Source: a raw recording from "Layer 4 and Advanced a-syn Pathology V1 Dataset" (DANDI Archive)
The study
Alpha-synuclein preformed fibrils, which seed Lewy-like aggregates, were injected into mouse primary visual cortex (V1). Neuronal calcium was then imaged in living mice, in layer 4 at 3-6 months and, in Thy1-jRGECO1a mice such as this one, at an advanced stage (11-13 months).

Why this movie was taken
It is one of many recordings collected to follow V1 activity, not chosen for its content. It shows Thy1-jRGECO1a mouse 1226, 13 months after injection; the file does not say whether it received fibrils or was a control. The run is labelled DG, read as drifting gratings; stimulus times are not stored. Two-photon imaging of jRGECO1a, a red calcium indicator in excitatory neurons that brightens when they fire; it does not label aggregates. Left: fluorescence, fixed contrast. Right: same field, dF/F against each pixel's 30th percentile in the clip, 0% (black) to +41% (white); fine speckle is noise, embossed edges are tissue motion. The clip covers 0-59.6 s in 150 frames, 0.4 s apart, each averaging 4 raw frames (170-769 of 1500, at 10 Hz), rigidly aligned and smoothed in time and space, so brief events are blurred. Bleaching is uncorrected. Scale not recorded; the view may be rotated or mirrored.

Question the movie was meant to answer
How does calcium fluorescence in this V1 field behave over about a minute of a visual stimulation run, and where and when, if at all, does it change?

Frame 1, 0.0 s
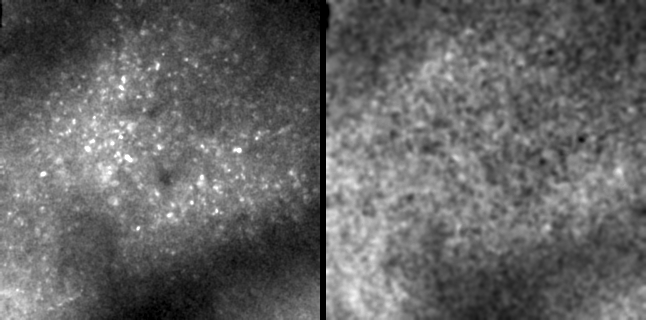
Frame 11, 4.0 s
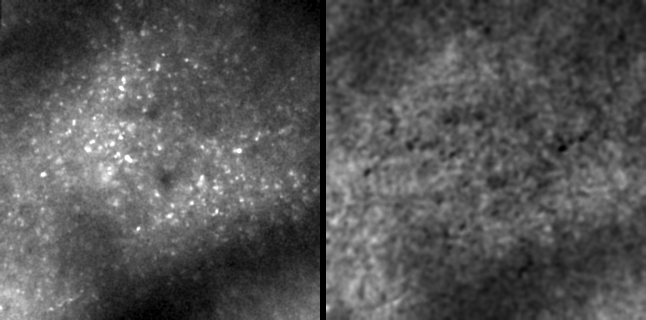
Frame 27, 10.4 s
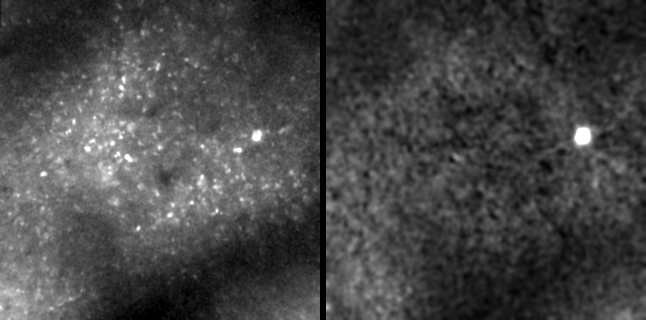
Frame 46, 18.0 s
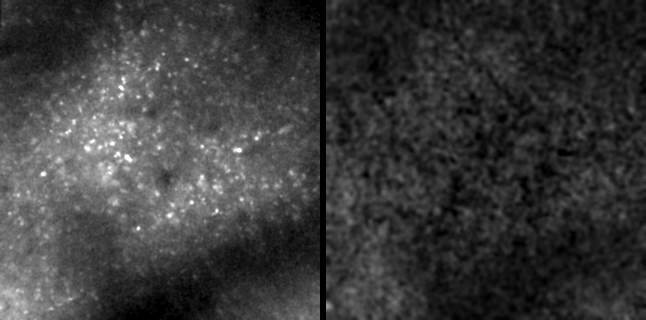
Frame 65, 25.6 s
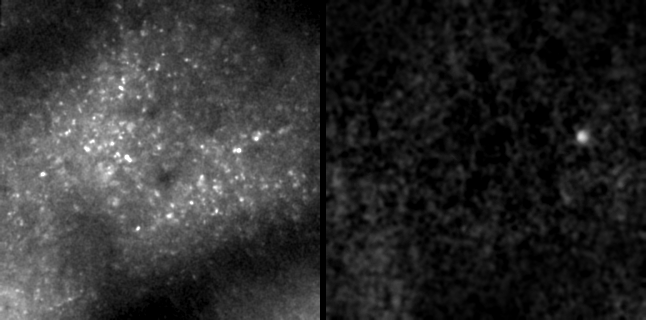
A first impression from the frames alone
A calcium plateau lasting about 8 s in one isolated cell or swollen neurite. Frames: one rounded area starts to brighten at 5.6-6.0 s, exceeds the dF/F display from 6.4 to about 14.4 s, and is near rest by 18.0 s, with a shoulder and then a steeper fall. No other discrete structure joins. Knowledge: jRGECO1a in Thy1 neurons decays in a fraction of a second, so one short burst cannot hold the signal this long. Inference: sustained or repeated spiking, a dendritic plateau potential, slow extrusion or release from internal stores. An abnormally active cell in an aged and possibly seeded cortex is possible, but one cell of unknown treatment cannot show it. The length and isolation are unusual for a grating response in a field this quiet.

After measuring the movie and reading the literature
One neuron's long calcium bout in quiet cortex
In a one-minute clip of mouse visual cortex where no other cell passed the detection threshold, one nerve cell and its nearby branches stayed bright for about seven seconds in unequal steps and then brightened twice more weakly, which fits a run of repeated firing whose cause is unknown.

Needed but impossible here: treatment, stimulus times, locomotion and the raw 10 Hz trace. So cause is untested, and every claim below concerns one cell in one mouse.

In this clip 1 cell passes threshold. It brightens from 5.6 s, stays high to about 14 s and is near rest by 18 s. The event is real: puncta nearby hold position and sharpness, and a blind scan finds three branches brightening with the soma (p = 0.005, 0 of 400, 0.0025). It is a neuron with proximal processes, not a bright body drifting through the plane. The first reader's text needs three changes. The flat top is largely clipping; unclipped pixels step up, peak at 10.8 s, drop by nearly half, and hump again at 13.2 s. The cell is active again at 24-28 s and near 30.5 s. And its own branches join, although no other cell does.

A train of bursts is the best account. Spikes riding on a plateau depolarisation would look the same. The fall after the last hump, 1.34 s to half, is slower than the typical event (medians 0.61-0.95 s) but inside the spread of three other clips, so somewhat slow clearance is not excluded.

How unusual is it? No complete unbroken bout of 6 s occurs in 259 other cells in five clips. But total active time is ordinary: cells elsewhere spend up to 9-14 s above half-maximum. One slow rise in 493 is cut off by the clip end, and a looser measure gives 1 of 464 events at 6.0 s. The other 13-month clip of this mouse also has one lone cell, with three shorter bouts; it is a related pattern and not a repeat.

Both quiet clips detect injected bursts as well as the busy clip from a month before, which had 73 active cells, so noise does not explain the quiet. Depth, window condition and background might. A 4 s neuropil rhythm, probably the gratings, is clear in three other grating clips, weak here and absent in 643. Averaging and smoothing may have fused separate bursts, and the excerpt covers 600 of 1500 frames.

The record states no result, and no source paper was found. Nearest is raised S1 activity with unchanged kinetics after striatal fibrils (PMC8643497). What is left as new is one well-described bout: ordinary neuronal activity until treatment and behaviour are known.

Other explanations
Bursts riding on a depolarised plateau: not excluded, about 15%; calcium alone cannot separate it (PMC11452489). 
Slow clearance or store release in an unhealthy cell: about 10%; for it, the 1.34 s half-decay; against it, steps, recurrence, and a 0.62 s half-decay in the last bout. 
Axial movement: about 2%; puncta, focus and registration are stable. 
Display: accounts for the flat top only. 
Ordinary grating response: not favoured, not excluded. A 4.0 s neuropil rhythm, probably the stimulus (inference), is clear in 636, 493, 477 (amplitude 1.5-2.5%, 0% of background frequencies as large), weak in 641 (0.5%, 8%) and absent in 643 (0.2%, 38%); the cell has no significant 4 s power (15%), though its ratio to background is 4.1. Stimulus times are missing. 
Behavioural state: not recorded, open. 
Aggregate-driven hyperactivity: cannot be tested here.

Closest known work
Nearest: PMC8643497 (opened at passages): striatal fibrils, S1 imaging at nine months, more frequent and larger transients, single-transient kinetics unchanged. Differs in area, seeding site and population design. Left over here: one described multi-second bout in one V1 neuron, with no group comparison. 
PMC6181368 (opened at passages): Thy1-jRGECO1a in V1, half-decay 110-180 ms by line in anesthetised mice, lysosomal accumulation; same reporter, no such bout in the passages read. 
PMC8651654 (opened at passages): persistently highly active cells in awake APPPS1 mice, by rate and not bout length. 
PMC11452489 (opened at passages): spikes on plateaus make strong calcium transients in culture. 
PMC11785254 (opened at passages): fibril-treated rodents, cortical hyperexcitability; no V1 result in the passages read.

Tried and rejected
AGAINST MY READING. Total time above half-maximum is not unusual: 7.6 s here, but up to 9.6 s in 636, 11.6 s in 493, 9.2 s in 477 and 13.6 s in 585; only an unbroken bout of this length is rare. With a check's summed half-width, 1 of 464 events in the other four clips reaches 6.0 s (585). One cell in 493 shows a slow rise of 10.8 s cut off by the clip end, which my complete-event counts leave out. My earlier count of 643 as a repeat summed separate bouts and is withdrawn. Half-decay is slower than most events. 
SENSITIVITY: injected 30% single bursts pass the 0.12 threshold 44% (641), 52% (643), 56% (636) of the time, all pass 0.08, and 10% bursts are missed in all three. Detection is equal, so the quiet is not just pixel noise; signal diluted by out-of-focus or lysosomal background is not tested. 
PROCESSING: 4-frame averaging, 1-2-1 smoothing and the 30th-percentile baseline cannot create a local 7 s bout with branches, but merge steps under about 1 s, may turn separate bursts into one bout, and clip the top. The clip is 600 of 1500 frames; how that window was picked is not stated, so event rates are not representative. 
NOT RUN (data absent): raw 10 Hz trace, full runs, stimulus and locomotion times, treatment groups. Field match of 643 to 641: no convincing match.

